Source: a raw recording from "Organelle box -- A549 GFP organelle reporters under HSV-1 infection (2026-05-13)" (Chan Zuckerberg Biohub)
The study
Live A549 human lung adenocarcinoma cells, each well carrying one of eight GFP-tagged organelle markers, were left uninfected or given mCherry-tagged herpes simplex virus 1 (HSV-1) at MOI 3 and imaged on a spinning-disk confocal.

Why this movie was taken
It is one of 16 fields from infected well C2; 8 fields of well D2 are the uninfected control for this marker. The collection pairs organelle, label-free, virus and DNA signals in the same fields; nobody chose this field for what it shows. Top left: GFP-tagged MAP4, marking microtubules (maximum projection, which may not span the full cell depth). Top right: label-free phase, one plane. Bottom left: the virus's mCherry, which reports infected cells, one plane. Bottom right: Hoechst (DNA), one plane. There are 8 frames, at 0, 3, 6, 9, 12, 15, 18 and 21 h after virus was added; 0.352 µm per pixel. Fluorescence is shown at gamma 0.7 with fixed contrast, and the brightest parts can saturate. Bleaching, drift and focus are not corrected. Cells can move, divide or detach unseen between frames, and fields of one well may overlap.

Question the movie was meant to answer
Do the microtubule marker, cell shape, viral mCherry and DNA signal change over 21 h after virus is added, and if so, when and in which cells?

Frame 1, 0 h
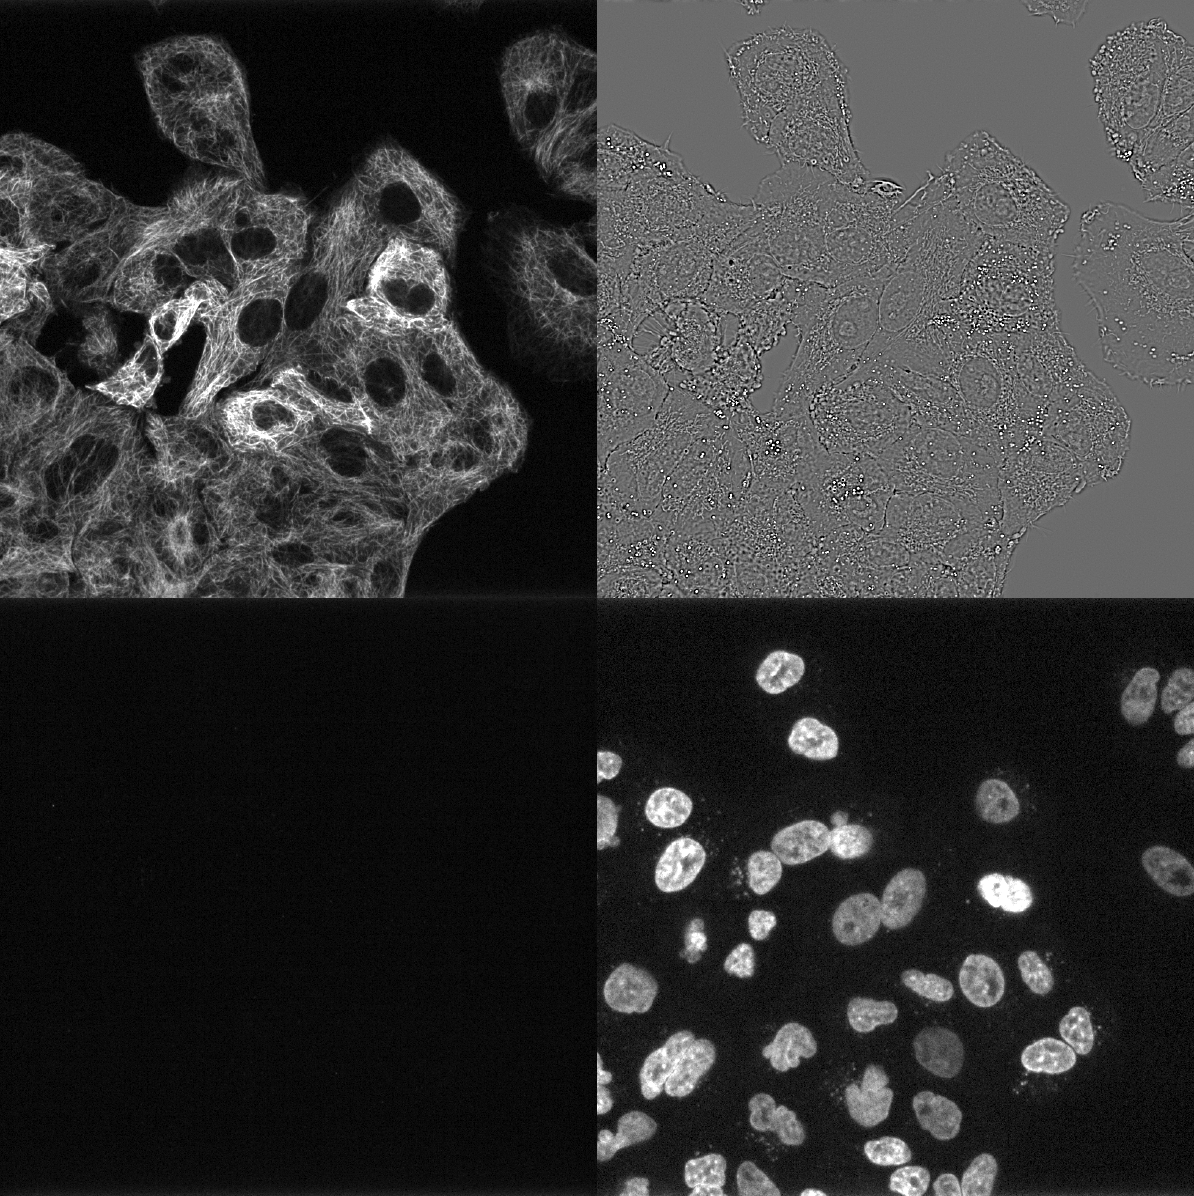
These A549 lung epithelial cells are still in their pre-infection state, growing as a cohesive island with free edges and a few cells at its margin. MAP4 binds along the microtubule lattice and helps stabilise it, so the GFP shows the interphase network: fine filaments fill each cytoplasm, run in parallel bundles in elongated cells, and curve around nuclei, which exclude the marker and appear as dark ovals. A few compact cells, including one with a paired or bilobed nucleus, are much brighter, probably because they express more MAP4 or are thicker in projection.

Hoechst shows mostly oval nuclei with textured chromatin and dark patches that are probably nucleoli. Several are lobed, and none is clearly in mitosis, so this variety predates any viral effect.

HSV-1 is known to send incoming capsids toward the nucleus by dynein on these microtubules, then transcribe and replicate its DNA inside the nucleus. The mCherry panel is essentially dark, as expected before new viral protein has accumulated; it cannot tell whether particles have already bound or entered. The experiment now asks which cells switch on viral mCherry, and whether microtubule rearrangement, rounding and chromatin changes follow in those same cells.

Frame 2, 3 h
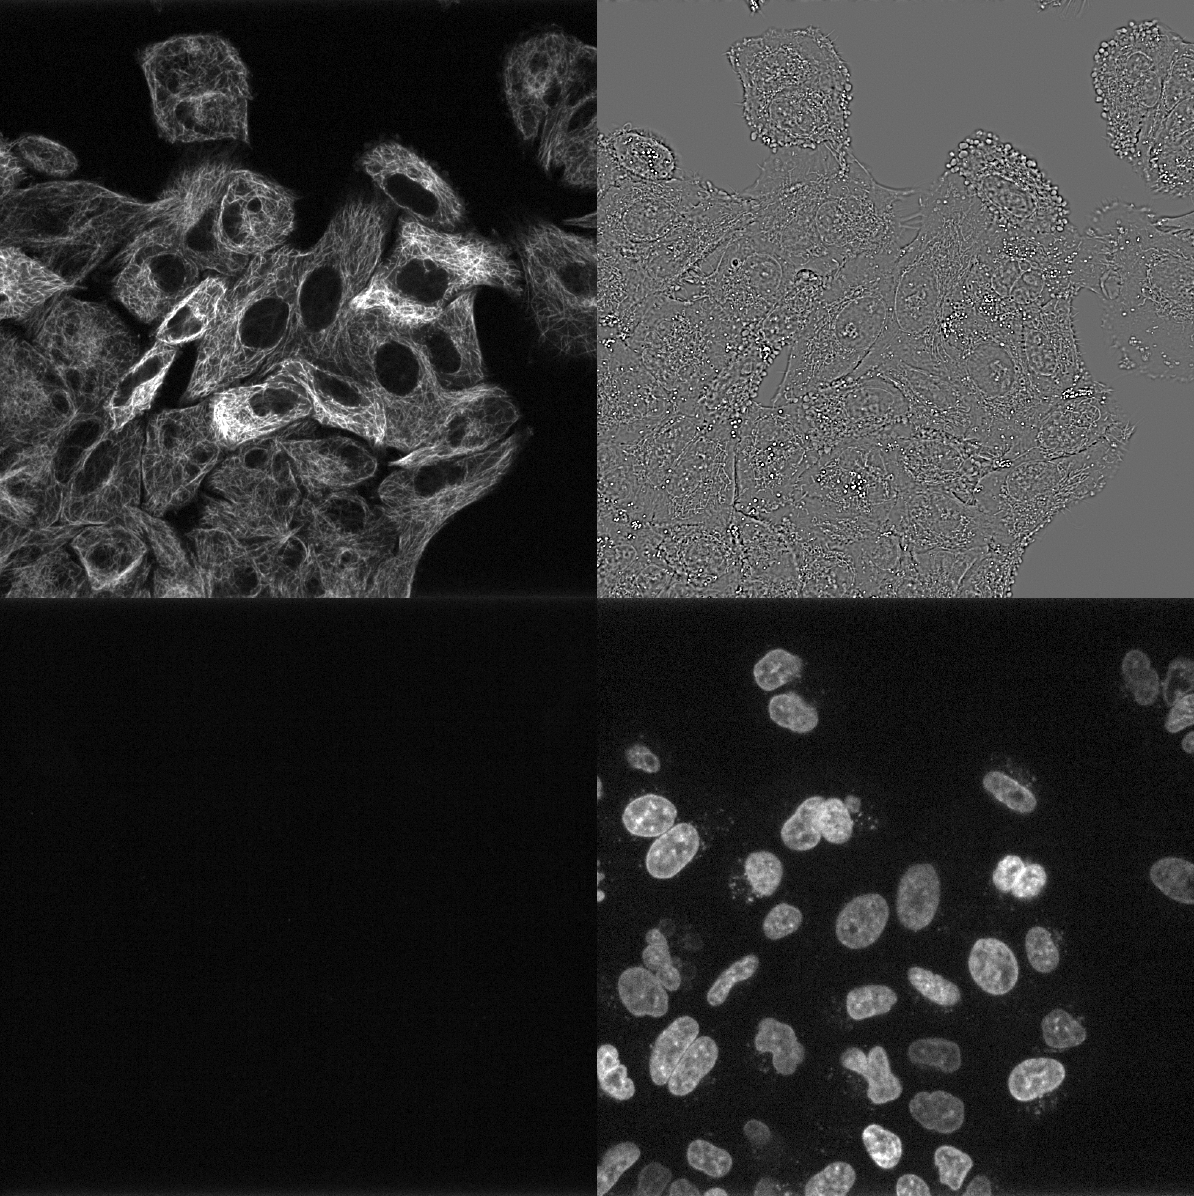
The cells are still remodelling and migrating, with no viral mCherry detectable at 3 h. In other work HSV-1 genomes can reach nuclei and begin early transcription by this time, so a dark reporter doesn't show that these cells are uninfected.

MAP4 still marks continuous filaments and perinuclear meshes, so the microtubule network has not collapsed. The bright cell with the bilobed nucleus has spread from a compact form toward the island's free edge, while cells around the internal gap have elongated and narrowed it. In contrast, the upper-right margin cell has drawn its microtubules into a compact oval around a more elongated nucleus, with rounded protrusions in phase along its outer edge. This is probably local retraction with blebbing; early viral stress or ordinary edge dynamics could cause it.

Hoechst dims in many nuclei, but their chromatin remains textured. Dye loss, bleaching or focus could explain such a widespread drop, so it isn't evidence of viral chromatin remodelling.

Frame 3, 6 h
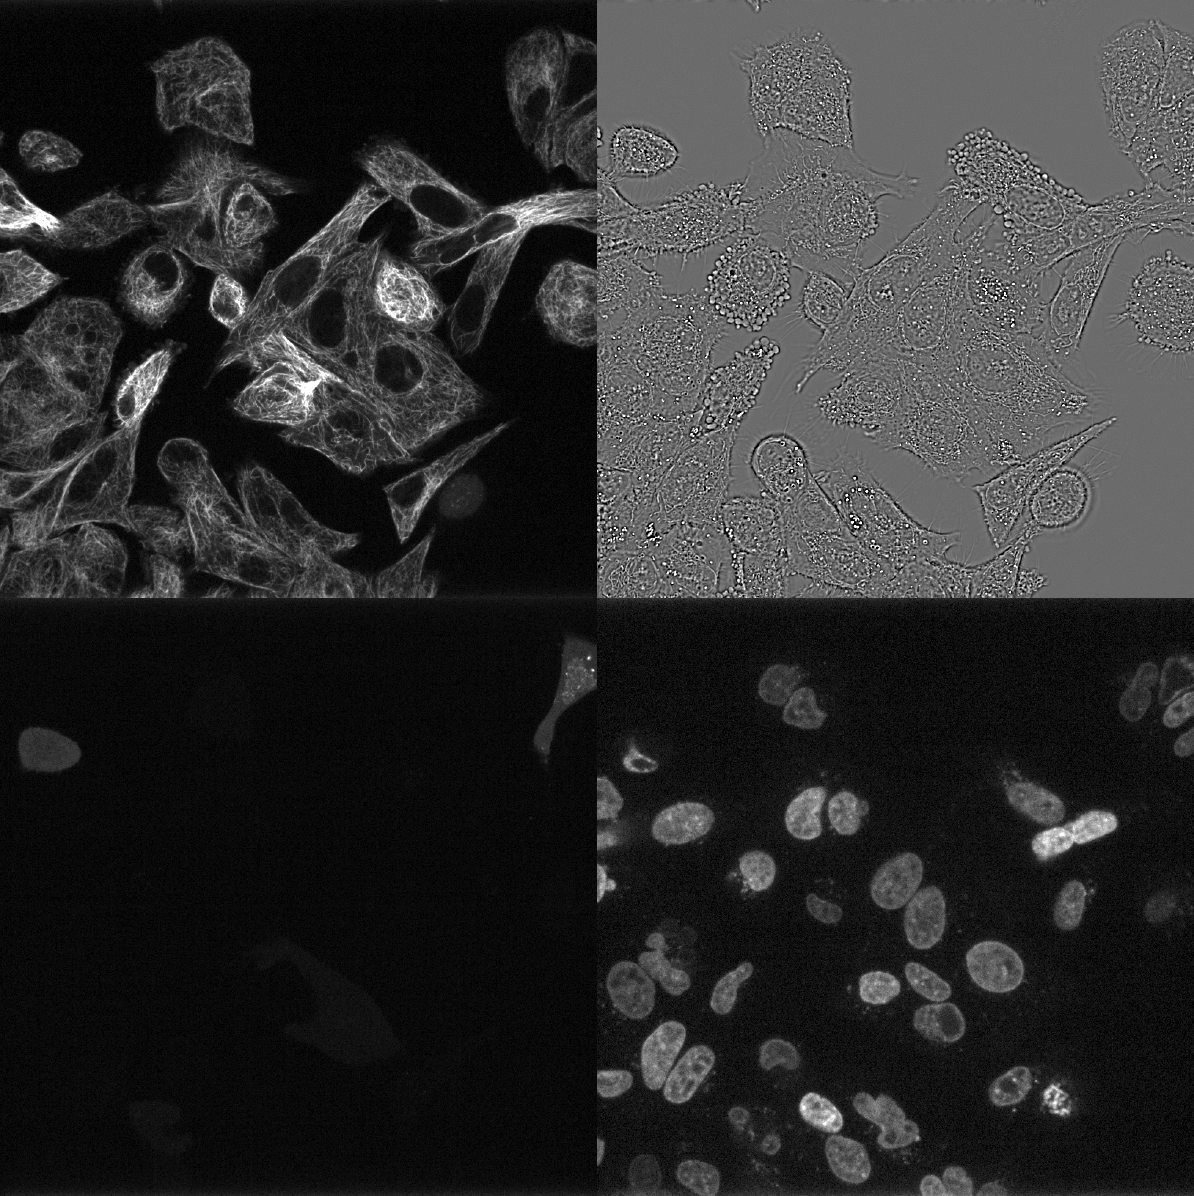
The infection has become visible in a few cells, while the epithelial sheet comes apart around many that remain dark. Viral mCherry now fills a small oval cell at the left margin and an upper-right edge cell, which also has bright puncta. It is fainter in a central flattened cell and another near the lower left. Reporter timing evidently varies from cell to cell.

Wide gaps have opened as cells retract into spindles or rounded, blebbed forms, most without detectable mCherry. Cells in three uninfected fields instead kept spreading and closing gaps from 3 to 6 h, while three fields of the infected well all lost cover. Culture or imaging stress is therefore an unlikely cause, although each condition is one well; the dark cells may be infected but not yet reporting, or responding to infected neighbours. Retraction has reorganised their microtubules without dissolving them. The faintly positive central cell has sparser, wavy filaments and a nucleus with a dark hollow, and the small positive cell's DNA forms a rim. Both nuclei could hold early viral replication compartments, but nucleoli or nuclear folds could explain them.

One rounded cell with clumped DNA and diffuse MAP4 could be mitotic or dying. The compact upper-right margin cell has stretched out a little but is still heavily blebbed, so its retraction is not yet resolved.

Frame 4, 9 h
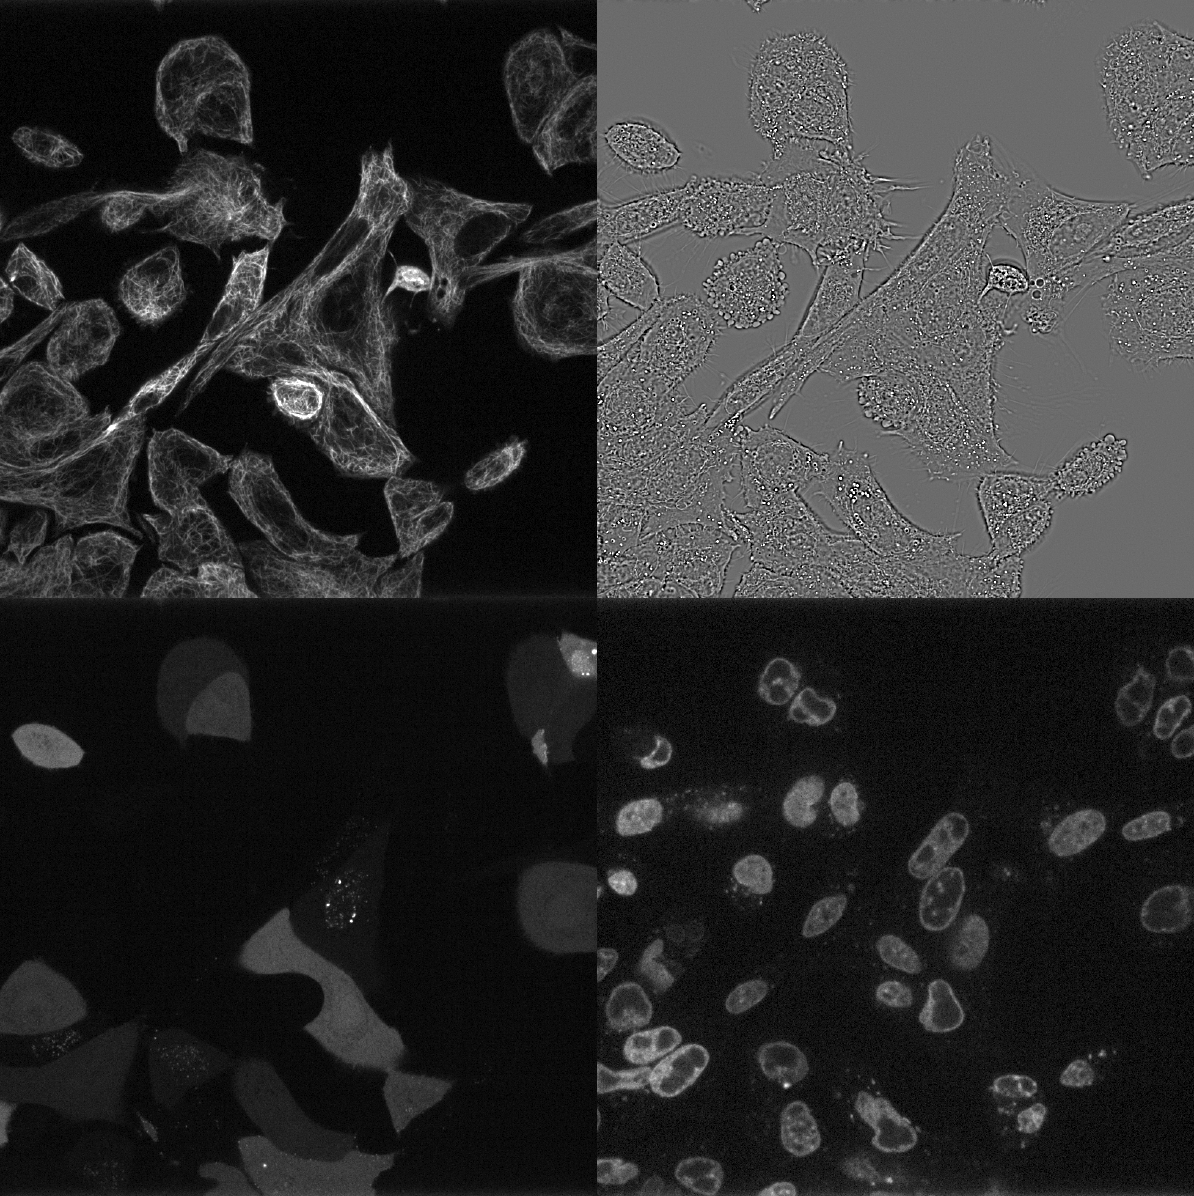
Viral gene expression has spread through much of the island, and infected nuclei are now being reorganised. Viral mCherry has appeared in many cells that were dark or barely above background at 6 h, including the upper pair, the large rounded cell at the right and several at lower left, while the central flattened cell has brightened strongly. In many of these cells Hoechst shows a thin chromatin rim around dark hollows, which favours the 6 h suggestion of replication compartments: in other work, these expand and push host chromatin to the nuclear edge (PMC6832731). Uninfected nuclei almost never show such rims. Several weakly positive cells have mCherry puncta over remodelled nuclei, possibly viral protein assemblies, though the tagged protein isn't specified.

Infected cells keep filamentous MAP4, so microtubules outlast this nuclear change. Two bright-MAP4 cells have contracted sharply without detectable mCherry, so contraction doesn't track the reporter. In contrast, what is probably the blebbed upper-right margin cell has smoothed its edge and spread into a triangle, still reporter-dark, so its retraction was reversible. Two small, dark cells with filamentous MAP4 now lie near where the cell with clumped DNA rounded up, making mitosis more likely than death there.

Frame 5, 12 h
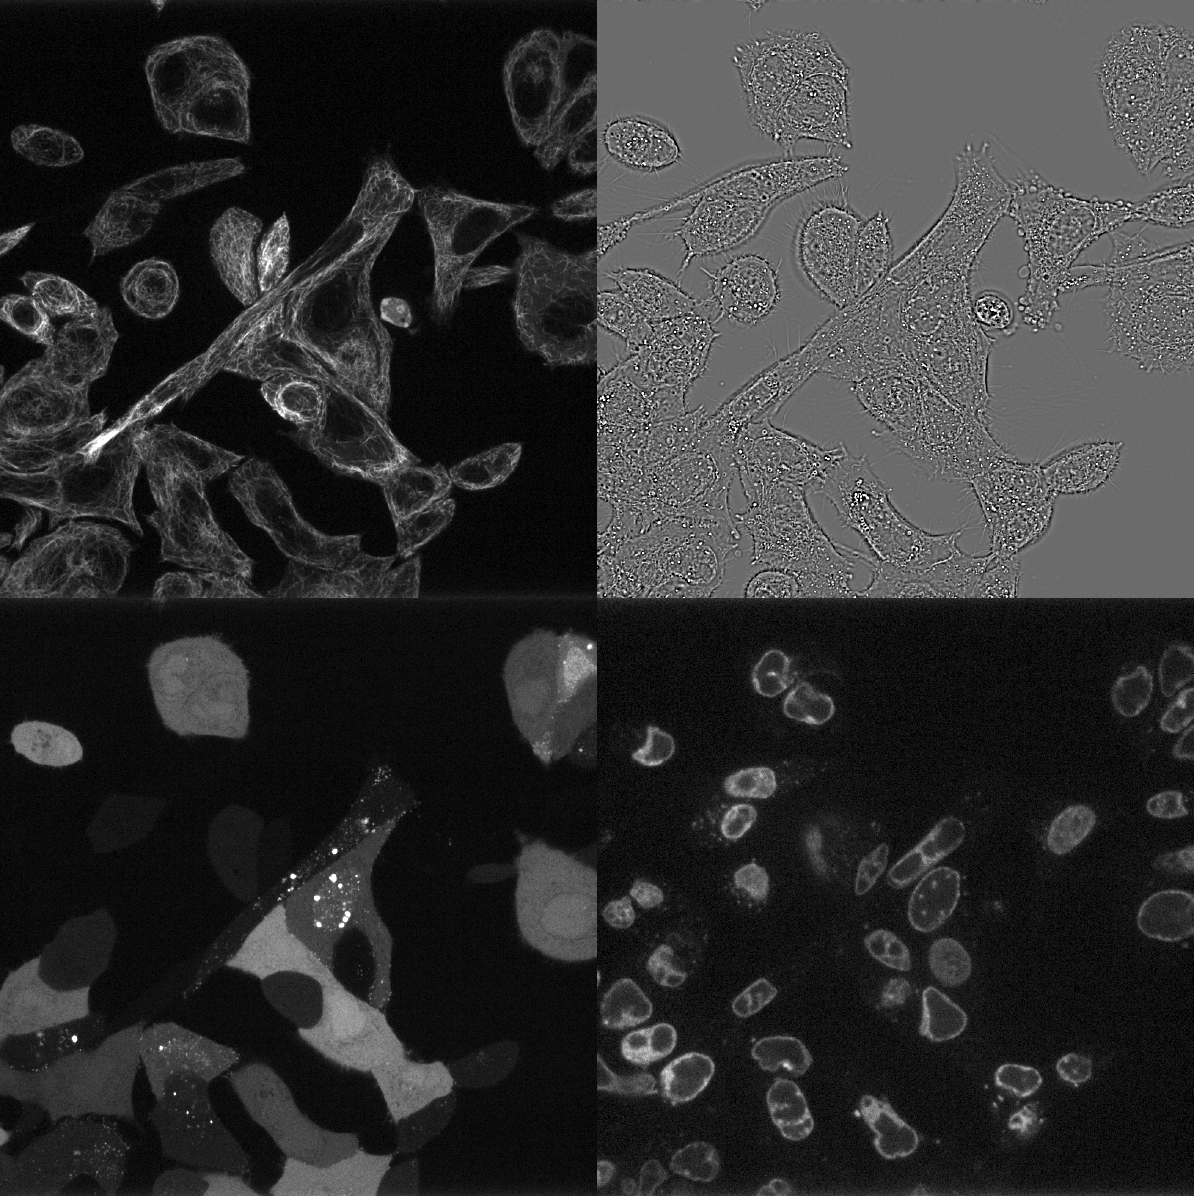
Viral expression has now reached most of the island, and nuclear remodelling is following it into newly reporting cells. The upper pair, the large right-hand cell and the central flattened cell have brightened, with more mCherry in their nuclei than in their cytoplasm, as the right-hand cell already showed at 9 h. The upper pair, unequal at 9 h, now matches because the weaker cell gained roughly sevenfold against about twofold in its partner. Each keeps its own boundary and MAP4 array, so separate expression fits better than fusion.

Hoechst rims and hollows are now more widespread. In the central flattened cell, a second nucleus within the same mCherry-filled outline is only now opening pockets beside one already rimmed at 9 h, so two nuclei that appear to share a cytoplasm remodel at different times. The contracted central bright-MAP4 cell has become faintly positive while its chromatin stays patchy without a clear rim; its contraction may have preceded detectable reporting. The reporter-dark triangular and central oval cells retain finely textured chromatin, strengthening the link between infection and hollowing.

In the neighbouring central cell, nuclear puncta have enlarged, probably as viral protein assemblies grow or merge. Most positive cells keep MAP4 filaments, but the large right-hand cell's look sparser and wavier, suggesting network reorganisation. The other contracted cell is now a small, reporter-dark, vacuolated sphere, probably dying.

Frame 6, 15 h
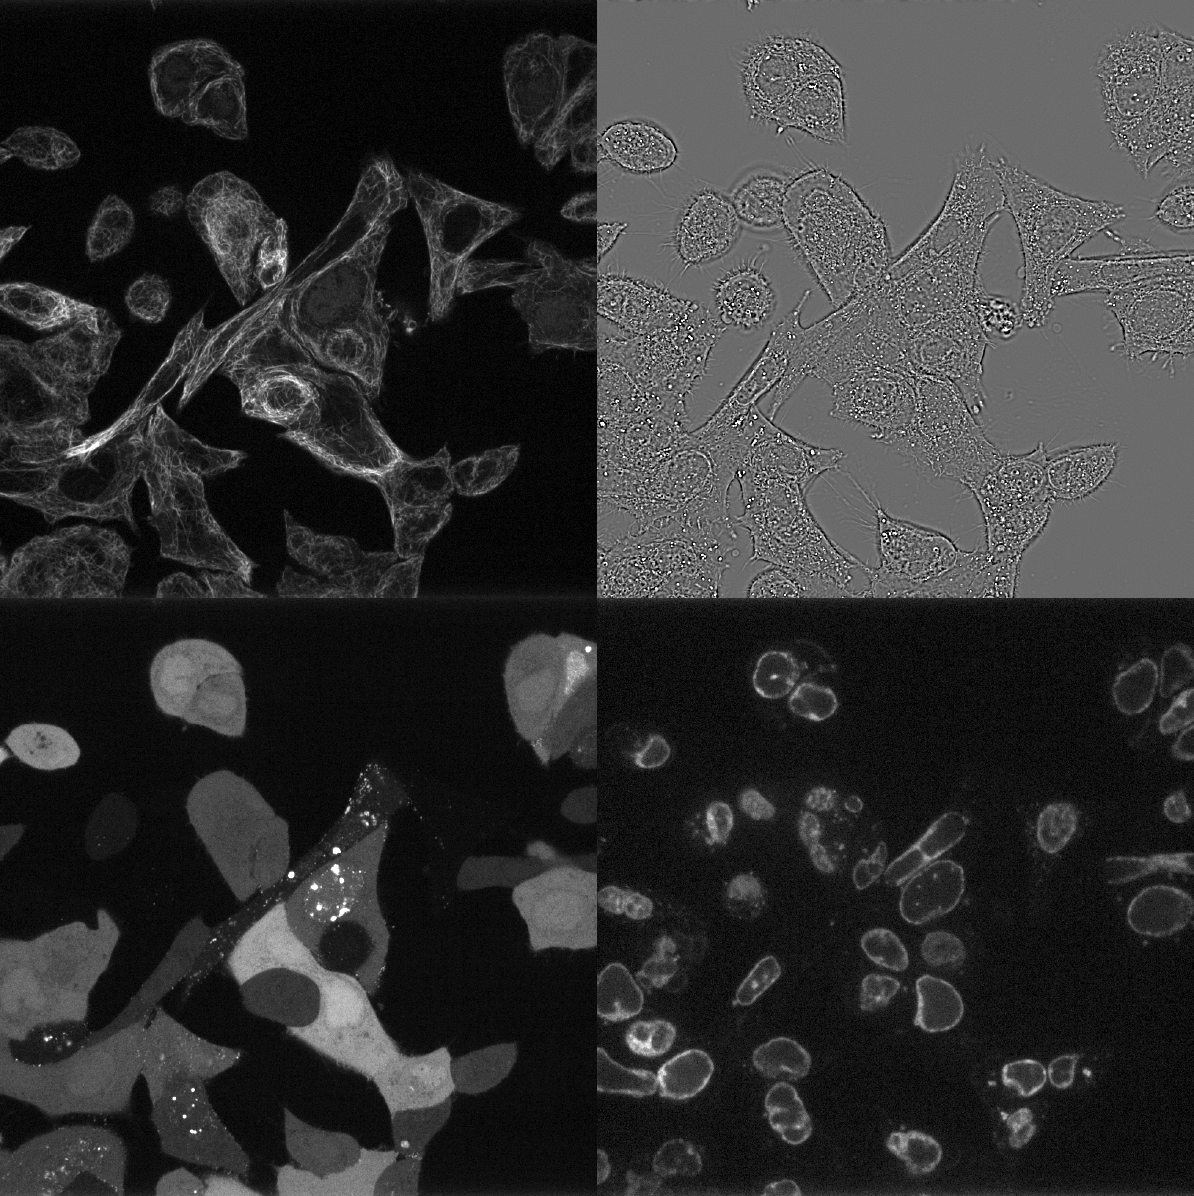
Infection is now advanced across much of the island, and two infected nuclei have begun to fill with the microtubule marker. In the central cell with large nuclear puncta and in the large right-hand cell, a smooth GFP haze now occupies nuclei that looked empty of MAP4 at 12 h, rising about fourfold and threefold, while the reporter-dark triangular cell's nucleus stays dark. MAP4, or a fragment carrying the GFP, has probably entered or been released into these nuclei, although cytoplasm above them in the projection could contribute.

Some neighbours now carry similar mCherry. In the pair beside the long spindle and the pair at the left margin, the weaker cell has risen to its partner's level. The spindle pair keeps an internal boundary and a threefold difference in MAP4, which fusion should have mixed, so parallel expression is likelier there. The broader cell of that pair does show several Hoechst bodies, from a lobed or fragmenting nucleus or several nuclei. The upper pair has diverged across a sharper boundary, which also argues against fusion.

Attachment is failing in places: a positive lower cell has contracted, leaving thin retraction fibres, while the upper-left spindles have become ovals with little or no mCherry. The contracted central bright-MAP4 cell, however, has re-spread. MAP4 filaments persist in most positive cells, so retraction still doesn't require network loss. The reporter-dark vacuolated sphere has lost its MAP4 body to fragments, supporting death.

